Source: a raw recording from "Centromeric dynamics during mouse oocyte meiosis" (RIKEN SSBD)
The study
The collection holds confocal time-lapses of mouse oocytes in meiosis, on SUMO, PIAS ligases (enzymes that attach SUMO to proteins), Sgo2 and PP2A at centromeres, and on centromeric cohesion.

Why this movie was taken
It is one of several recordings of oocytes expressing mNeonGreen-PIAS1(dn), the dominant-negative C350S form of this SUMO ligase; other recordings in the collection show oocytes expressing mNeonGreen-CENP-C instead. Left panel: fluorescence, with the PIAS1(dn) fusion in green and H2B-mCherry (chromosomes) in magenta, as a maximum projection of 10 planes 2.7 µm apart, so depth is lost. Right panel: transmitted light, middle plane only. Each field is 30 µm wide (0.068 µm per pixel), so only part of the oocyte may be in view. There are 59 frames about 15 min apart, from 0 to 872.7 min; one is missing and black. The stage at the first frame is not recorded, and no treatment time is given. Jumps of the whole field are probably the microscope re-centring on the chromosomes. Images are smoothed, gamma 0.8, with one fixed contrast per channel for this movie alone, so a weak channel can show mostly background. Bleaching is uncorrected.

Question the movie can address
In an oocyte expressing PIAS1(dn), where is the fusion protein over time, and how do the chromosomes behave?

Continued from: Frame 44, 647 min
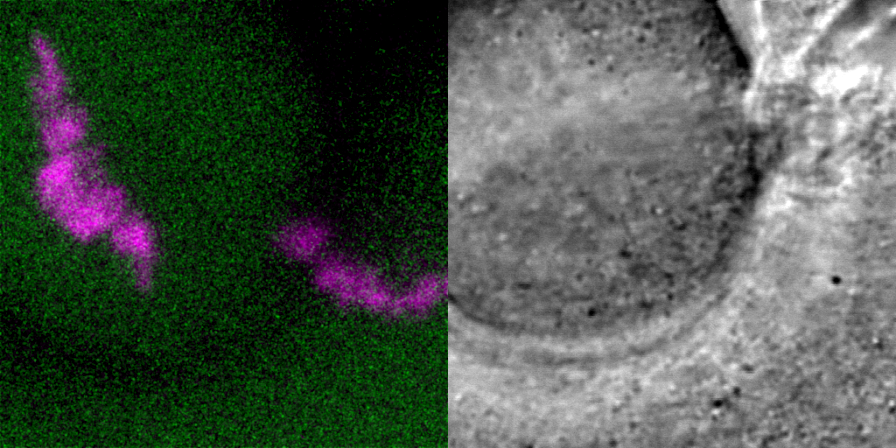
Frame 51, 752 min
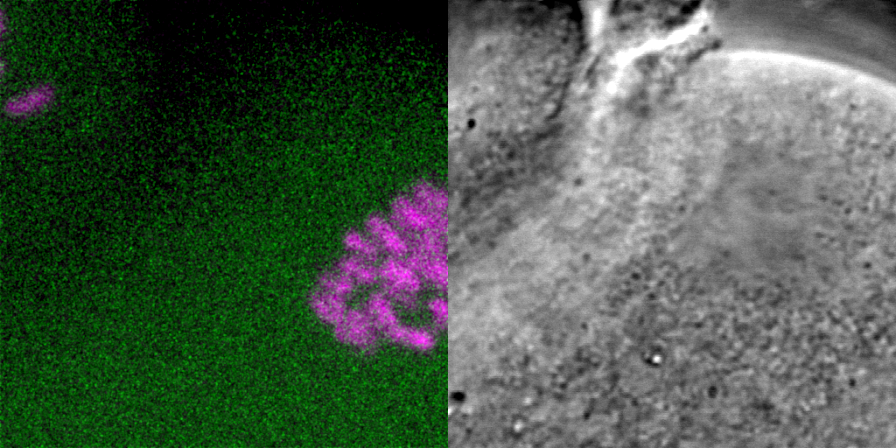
The oocyte leaves the merged, interkinesis-like state and is probably in prometaphase II, with no stable plate visible. By 662 min the curved band near its cortex has opened into separate rods, about 95 min after anaphase I began, close to when chromosomes become individual again in other mouse oocytes (PMC6680117). The set then changes outline repeatedly, partly leaves view, and by 752 min is a crowded field of short, variously tilted bodies about 12 µm long and cut off by the field edge. It lies in or beside a granule-poor zone beneath the cortex, as a meiosis II spindle would, though no microtubules are labelled. A plate turned face-on would look similar.

The probable polar-body set also resolves into branched, then compact separate bodies; its near-absence at 752 min reflects the shifted field. Dyads cannot be told from single chromatids, so centromeric cohesion remains untested.

PIAS1(dn) signal keeps rising in the oocyte cytoplasm but not in the probable polar body, and by 752 min it is roughly 1.6 times stronger in the oocyte. Continued translation mainly in the oocyte could explain this, though the polar body drifts toward the field edge. The fusion shows no enrichment on chromosomes.

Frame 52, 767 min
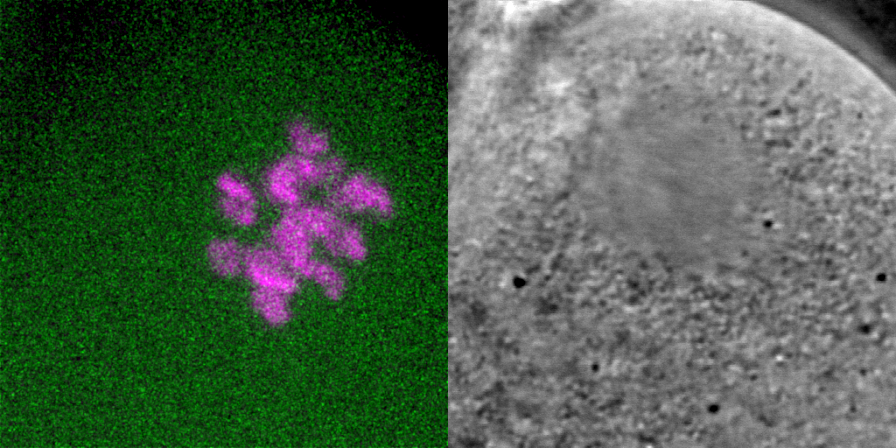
The oocyte still has condensed chromosomes without a stable plate, so it is probably in prometaphase II. With its own set fully in view, H2B spans about 12 by 14 µm, where the earlier 11 µm was cut short by the field edge. After allowing for the field shift, the set keeps its place relative to the cell border, but its crowded outline has loosened, and several bodies now protrude with gaps between them. About a dozen can be told apart, short of the 20 dyads expected, because the middle overlaps. One outlying body appears two-lobed, perhaps joined sister chromatids, but this cannot establish intact centromeric cohesion.

The set overlaps a granule-poor zone about 12 µm wide, with faint streaks that could be spindle fibres. Its centre lies several micrometres to one side of the zone's, which could mean incomplete congression or a tilted spindle crossing the single transmitted-light plane.

PIAS1(dn) remains diffuse, without chromosomal or centromeric enrichment.

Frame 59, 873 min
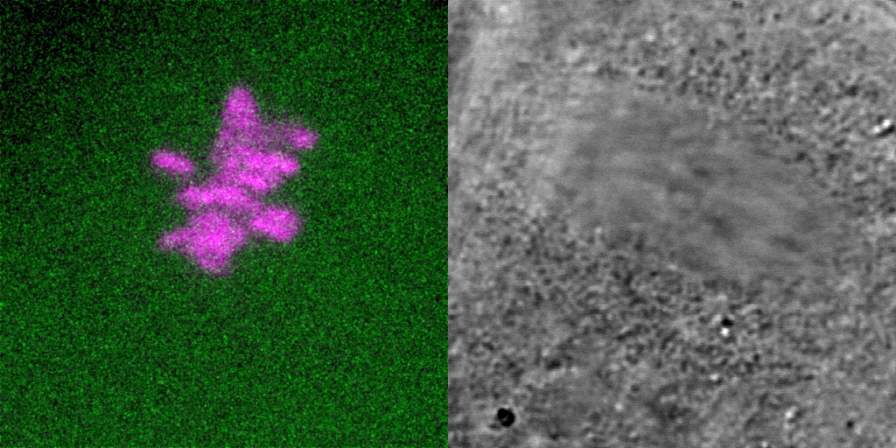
The oocyte has assembled a meiosis II spindle but does not hold a tight metaphase plate. By 782 min its granule-poor zone has lengthened to over 20 µm, with fibrous streaks along it, parallel to the nearby cortex. The chromosomes form a band across its middle, most compact at 782–797 min, when it is about 9 µm deep along the spindle, with many rods parallel to the streaks, as kinetochore pulling toward both poles would produce. The set is now centred, so its offset at 767 min was probably largely due to a tilted spindle.

From 813 min individual bodies stray toward either pole and the band deepens to 10–14 µm; one body remains out at both 858 and 873 min. In other mouse oocytes congression ends about 150 min after anaphase I begins and attachments then stay stable (PMC6680117), whereas these bodies stray at about 250–310 min. They could be dyads with unstable attachments or single chromatids released by weakened centromeric cohesion; H2B alone cannot tell. No sustained division into two sets occurs, which fits the usual metaphase II arrest. The misalignment cannot be assigned to PIAS1(dn) from one oocyte. The fusion stays diffuse at a level that has stopped rising, with no detectable centromeric enrichment.

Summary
The oocyte begins in prophase I, holding PIAS1(dn) inside an intact germinal vesicle. Between 45 and 75 min the envelope loses its barrier and the fusion spreads through the cytoplasm, while H2B-marked chromatin condenses; by 256 min about 20 bodies, the mouse bivalent number, can be resolved. For several hours these bivalents reorient within a disc that narrows from at least 24 to about 18 µm and rocks as one body. The side view at 512–542 min shows that this was probably largely a broad metaphase I plate seen end-on. Spindle microtubules and kinetochores, both unlabelled here, normally do this work.

Between 557 and 572 min the homologs separate, implying separase cleavage of arm cohesin. A membrane border lies between the two sets by 587 min. The chromosomes merge at 617–647 min, as in the brief interkinesis of other mouse oocytes (PMC6680117), without the fusion gathering into new nuclei, and are individual again by 662 min. By 782 min a fibrous, granule-poor meiosis II spindle carries a chromosome band across its middle. At 873 min that band is ragged, with a body straying toward a pole and no second division, as expected if metaphase II arrest holds.

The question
This movie answers partly. Location is fairly clear: PIAS1(dn) is nuclear at 0–45 min, then diffuse from 75 min and rising about six-fold by 767 min, with no detectable enrichment on chromosomes or centromeres. CENP-C fusions in the same collection do show centromere spots, but a small PIAS1(dn) pool could be lost in noise. The one local excess lies between the separating groups at 572 min. The chromosomes condense, remain paired as about 20 bivalents (256–497 min), segregate (572 min) and enter meiosis II with imperfect alignment (813–873 min). The fusion therefore did not prevent meiosis I in this oocyte. Whether it causes the misalignment cannot be judged from one oocyte, and centromeric cohesion is untested because dyads and single chromatids look alike. Nor does the movie show that endogenous SUMO ligase activity was inhibited.

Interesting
1. The meiosis II chromosomes do not hold a tight plate, and one body is off it at both 858 and 873 min. Unstable attachments or single chromatids from premature cohesion loss could explain this. Another PIAS1(dn) oocyte in the collection passes through a ragged band to a tight plate, so delay is possible too. I am confident of the raggedness, not the cause. Compare with wild-type PIAS1, label kinetochores and count centromeres per body.

2. Diffuse PIAS1(dn) climbs steadily after breakdown, in this and two other oocytes, and then levels off; in the probable polar body it does not keep pace. Continued translation refilling the diluted pool is the likely reason. Confidence is high for the rise, moderate for the cause, since depth and position also vary. Block translation after envelope breakdown, alongside uninjected oocytes.

3. The probable polar body is large, roughly 28 µm across or more. The spindle may have been too far from the cortex, or too long, when the furrow cut; compression or misidentifying the compartment could mislead. Confidence is low. Image whole oocytes with spindle and membrane labels, and compare polar-body volumes with controls.

